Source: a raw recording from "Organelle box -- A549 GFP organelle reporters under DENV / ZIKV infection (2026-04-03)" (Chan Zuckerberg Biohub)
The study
Live A549 human lung adenocarcinoma cells, each well carrying one GFP-tagged organelle marker, were filmed in 3D every 6 h on a spinning-disk confocal under four conditions: two uninfected replicate wells, Dengue virus and Zika virus. With this marker there are 17 uninfected, 8 Dengue and 9 Zika fields.

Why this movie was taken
It is one uninfected control field, from well A4, in a systematic collection and was not chosen for what it shows. Left: GFP-tagged RPL36, a marker for ribosomes, as a maximum projection that may not span the cells' whole depth, reduced in size and shown at gamma 0.7; the brightest parts can saturate. Right: the same field in label-free phase, one plane, reconstructed from brightfield. There are only 4 frames, at 0, 6, 12 and 18 h after the first; cells can move, divide or detach unseen between them. Filming began a few hours after virus was added to the infected wells; this well is an uninfected control. Scale 0.352 µm per pixel. Contrast is fixed; bleaching, drift and focus are uncorrected. Fields of one well may overlap and are not independent replicates.

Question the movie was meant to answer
Without virus, how are the ribosome marker's distribution and brightness, and the cells' shape and number, at each time point, as a baseline for the infected wells?

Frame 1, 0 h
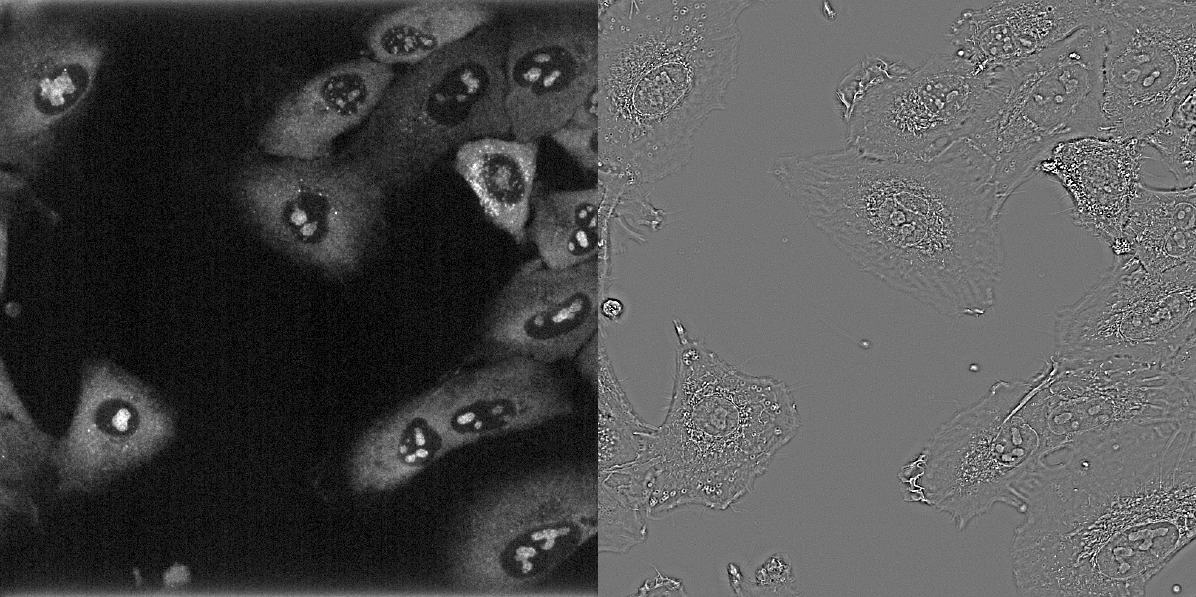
RPL36 is a protein of the large (60S) ribosomal subunit, so its GFP tag follows ribosomes from assembly to use. From other work, the protein is made in the cytoplasm and imported into the nucleus. It joins ribosomal RNA in nucleoli, and the new subunits are exported to translate mRNA. Dengue and Zika need host ribosomes to translate their RNA genomes at the ER, so this virus-free well shows what infected cells must be compared with.

Most cells appear to be in interphase with nucleoli intact: RPL36 is concentrated in one to several nucleoli, typically about three times brighter than the cytoplasm, low in the nucleoplasm, and spread through the cytoplasm, as expected if subunits leave the nucleus soon after assembly. The signal shows where the protein is, not how fast ribosomes are made.

The population is already uneven. Two neighbouring cells near the top carry many small nucleolar spots instead of a few large bodies. They meet at their tips, with blebs at that contact, so they are probably recent sisters re-forming nucleoli, though stress could also scatter them. One compact cell has granular cytoplasm about twice as bright as its neighbours' and a nucleolus no brighter than that cytoplasm; it may be stressed, express more marker, or simply be thicker. Two nuclei at lower right seem to share cytoplasm, either a binucleate cell or close neighbours. About fifteen cells, mostly flat and spread, leave much open substrate, so there is room to migrate and divide. None is clearly in mitosis.

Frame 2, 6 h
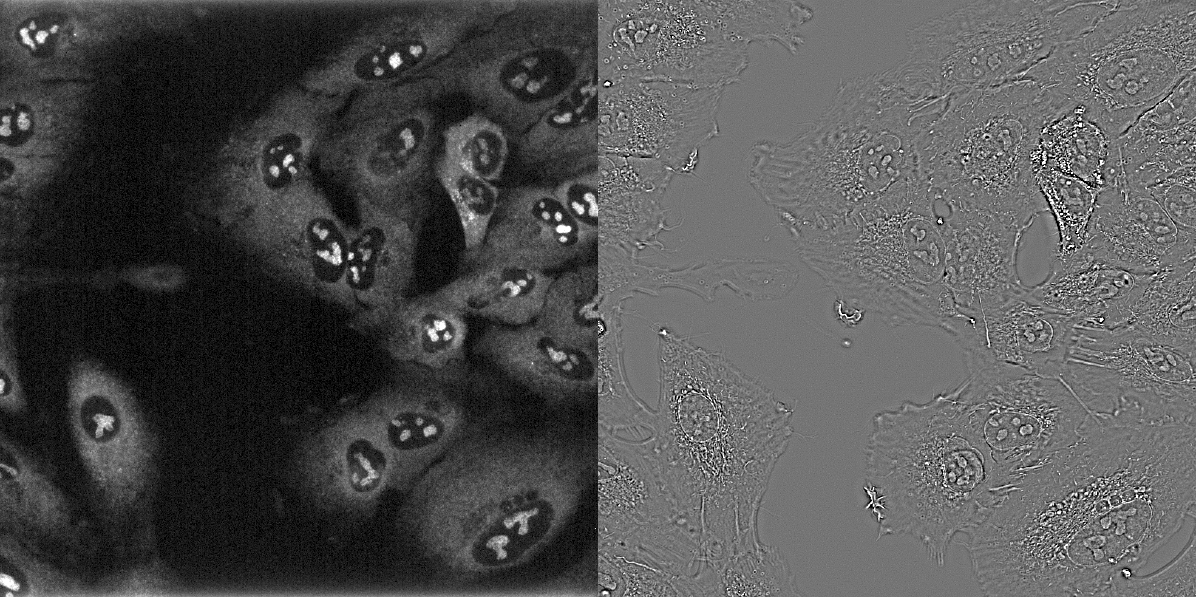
The uninfected population is growing and closing up: roughly 25 nuclei are now in view, up from about fifteen. Division probably accounts for part of the gain and migration for the rest, since several cells have entered at the left edge. No cell is clearly caught in mitosis, so any divisions probably fell between frames.

The best candidate is the compact cell with bright, granular RPL36. Two small cells with a sharp boundary now sit in its place. Both keep cytoplasm brighter than their neighbours' and relatively weak nucleoli, as expected if daughters inherited the mother's state, though their cytoplasm is dimmer and their nucleoli clearer than hers were. That makes failing health a less likely explanation for her earlier appearance. The upper-middle cluster has also gone from four nuclei to five, two of them touching, perhaps a second division.

The nuclei with many small nucleolar spots are gone, and nearly all nuclei carry a few larger nucleoli. This fits post-mitotic nucleoli fusing, though those cells cannot be traced with certainty. Some nucleoli are brighter than any seen at 0 h, but those of the isolated lower-left cell and the lower-right pair are somewhat dimmer and the large lower-right cell's are unchanged. The extra brightness therefore belongs to particular cells rather than showing that every cell gathered more RPL36.

The lower-right pair of nuclei stayed together, still without a clear boundary. One left-edge cell extends a thin, flared process containing RPL36 onto open substrate.

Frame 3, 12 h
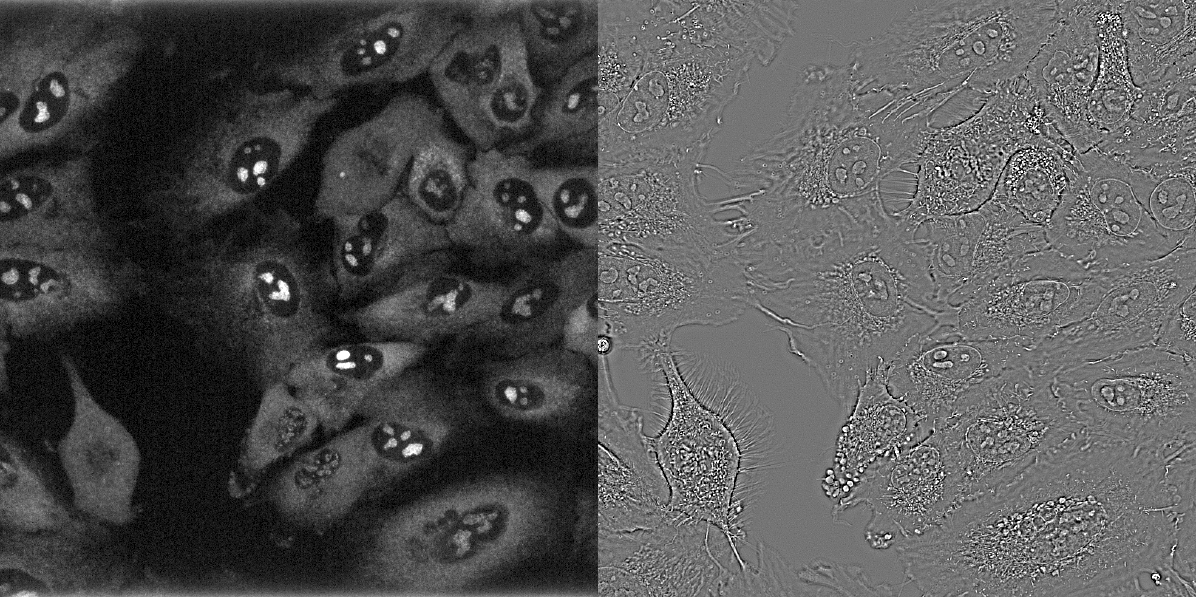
Uninfected cells are now caught dividing, and RPL36 shows how mitosis resets the nucleolus. The isolated lower-left cell had a bright nucleolus at 6 h. Now that signal is gone and the cell body has drawn in, still tethered by many retraction fibres. A compact upper-middle cell looks similar. In both, RPL36 fills the cell almost evenly except for a faint dark centre, probably condensed chromosomes after nuclear envelope breakdown; in the upper-middle cell it is drawn into a narrow bar, as chromosomes lined up on a spindle would be. In other cells, CDK1-cyclin B halts rRNA transcription at mitosis, and most nucleolar proteins disperse once the nuclear envelope breaks down [PMC4449194].

Two adjacent small cells at the open edge show the reverse step: many small nucleolar spots, barely brighter than the cytoplasm, and, in phase, blebs crowding the tip of one cell and its border with the other. They are probably new daughters re-forming nucleoli, strengthening the post-mitotic reading of the 0 h cells. They may come from one of the paired nuclei; its partner seems still in interphase, which argues against a binucleate cell.

The large lower-right cell's nucleoli are dimmer and more broken up, while its cytoplasm has brightened, so their strength relative to cytoplasm has roughly halved. A general loss of light would not do this; early prophase or nucleolar stress could, and a shift of focus is not excluded. About 28 cells now occupy more of the substrate, so a baseline must allow for normal nucleolar loss.

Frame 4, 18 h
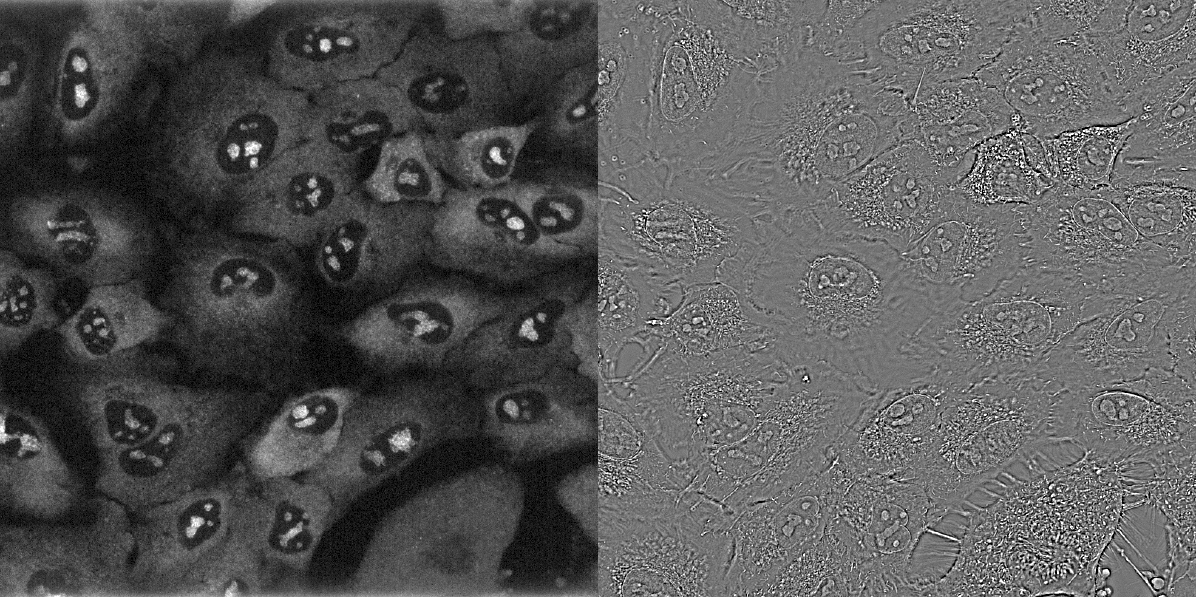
The uninfected cells have largely completed the cycle of nucleolar loss and recovery. Where the isolated mitotic cell stood, a flat cell area now holds two close nuclei, each with several well-formed nucleoli and no clear boundary between them. They are probably its daughters, still tightly apposed or left binucleate by failed cytokinesis. The upper-middle mitotic cell is also gone; its neighbours are all accounted for and two additional flat cells with nucleoli occupy its place, probably its daughters. The many-spotted, blebbing pair has likewise given way to spread cells with fewer, larger nucleoli, now three to four times brighter than the cytoplasm, consistent with fusion within 6 h. At the left edge two small neighbouring cells with several nucleoli each have appeared, either daughters of a division missed between frames or arrivals.

The large lower-right cell has now lost its nucleoli. Its body has drawn in on retraction fibres and a faint, broad dark patch lies where chromosomes would be, so it is probably in mitosis. If it is the same cell, six hours is long for prophase, so its broken-up nucleoli at 12 h more likely reflect an earlier pre-mitotic state or stress.

Just over 30 nuclei are visible and spreading cells have nearly closed the gap. The brightest nucleoli look dimmer, yet cytoplasmic RPL36 has stayed level, so bleaching alone is an unlikely cause; focus or a real shift remain possible. The nucleolus-to-cytoplasm ratio, still near three for a typical interphase cell, is a steadier baseline than brightness.

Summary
RPL36-GFP follows large ribosomal subunits: concentrated in nucleoli, low in nucleoplasm and spread through cytoplasm in interphase, as expected if subunits leave the nucleus soon after assembly. At 0 h, about fifteen uneven, mostly flat cells left much open substrate. By 6 h there were roughly 25 nuclei, through some mix of division and migration, and nearly all had a few larger nucleoli. At 12 h the isolated lower-left cell had lost its nucleolus, spread RPL36 almost evenly around a faint dark centre, and drawn in on retraction fibres, probably in mitosis; an upper-middle cell looked similar, with a bar-like dark centre. Two small cells, one heavily blebbing, carried many dim nucleolar spots, probably as new daughters. At 18 h, two nuclei with several nucleoli each stood where the isolated cell had been, two flat cells replaced the upper-middle one, and the large lower-right cell had lost its nucleoli. Just over 30 nuclei nearly closed the gap. The cycle of loss and recovery is inferred from separate snapshots.

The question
Partly answered. Distribution is clear in all four frames: strong nucleoli, low nucleoplasm and diffuse cytoplasm in interphase, with probable mitotic dispersal at 12 and 18 h. Shape is also clear: mostly flat, spread cells, increasingly crowded, with a few compact or drawn-in. Number rises from about 15 to 25, 28 and just over 30, but division cannot be separated from migration. Brightness is answered in part: typical cytoplasmic signal stays level, and interphase nucleoli are typically about three times brighter than cytoplasm, up to about 3.6 at 6 h, but individual cells range from about one to seven. Nucleolar peaks are highest at 6 h and lower by 18 h. Level cytoplasm argues against bleaching alone, but focus, cell thickness and saturation remain uncorrected. One field cannot give well-to-well variation or show how infected cells differ.

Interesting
First, one compact cell at 0 h has cytoplasm about twice as bright as its neighbours' and a nucleolus no brighter than it; two such cells, less extreme, sit there at 6 h. In the compact pairs nearby at 12 and 18 h the cytoplasm is closer to normal, and by 18 h one of the two has a strong nucleolus. This could be an inherited, slowly relaxing state of high expression or stress. Confidence is low to moderate; frequent imaging with lineage tracking and a stress reporter would test it.

Second, probable mitotic cells at 12 and 18 h draw in without rounding into spheres, and the isolated cell keeps long processes. Nucleolus-free cells in other uninfected fields, one with a clear chromosome-plate-like bar, are similarly drawn in, so this may be usual for these cells. Elsewhere, focal adhesion disassembly at mitotic entry is needed for rounding [PMC9106588]; persistent adhesion may limit it here, or cells may be caught early or late. Confidence is moderate; a DNA dye, five-minute imaging and softer substrates would help.

Third, the large lower-right cell has dimmer, broken-up nucleoli at 12 h, as its cytoplasm brightens, and none at 18 h. It could be pre-mitotic remodelling or nucleolar stress, including transcription arrest without mitosis. The drawn-in body and dark central patch favour mitosis at 18 h; confidence in the 12 h reading is low. Histone imaging, nascent rRNA labelling and p53 staining could distinguish these.

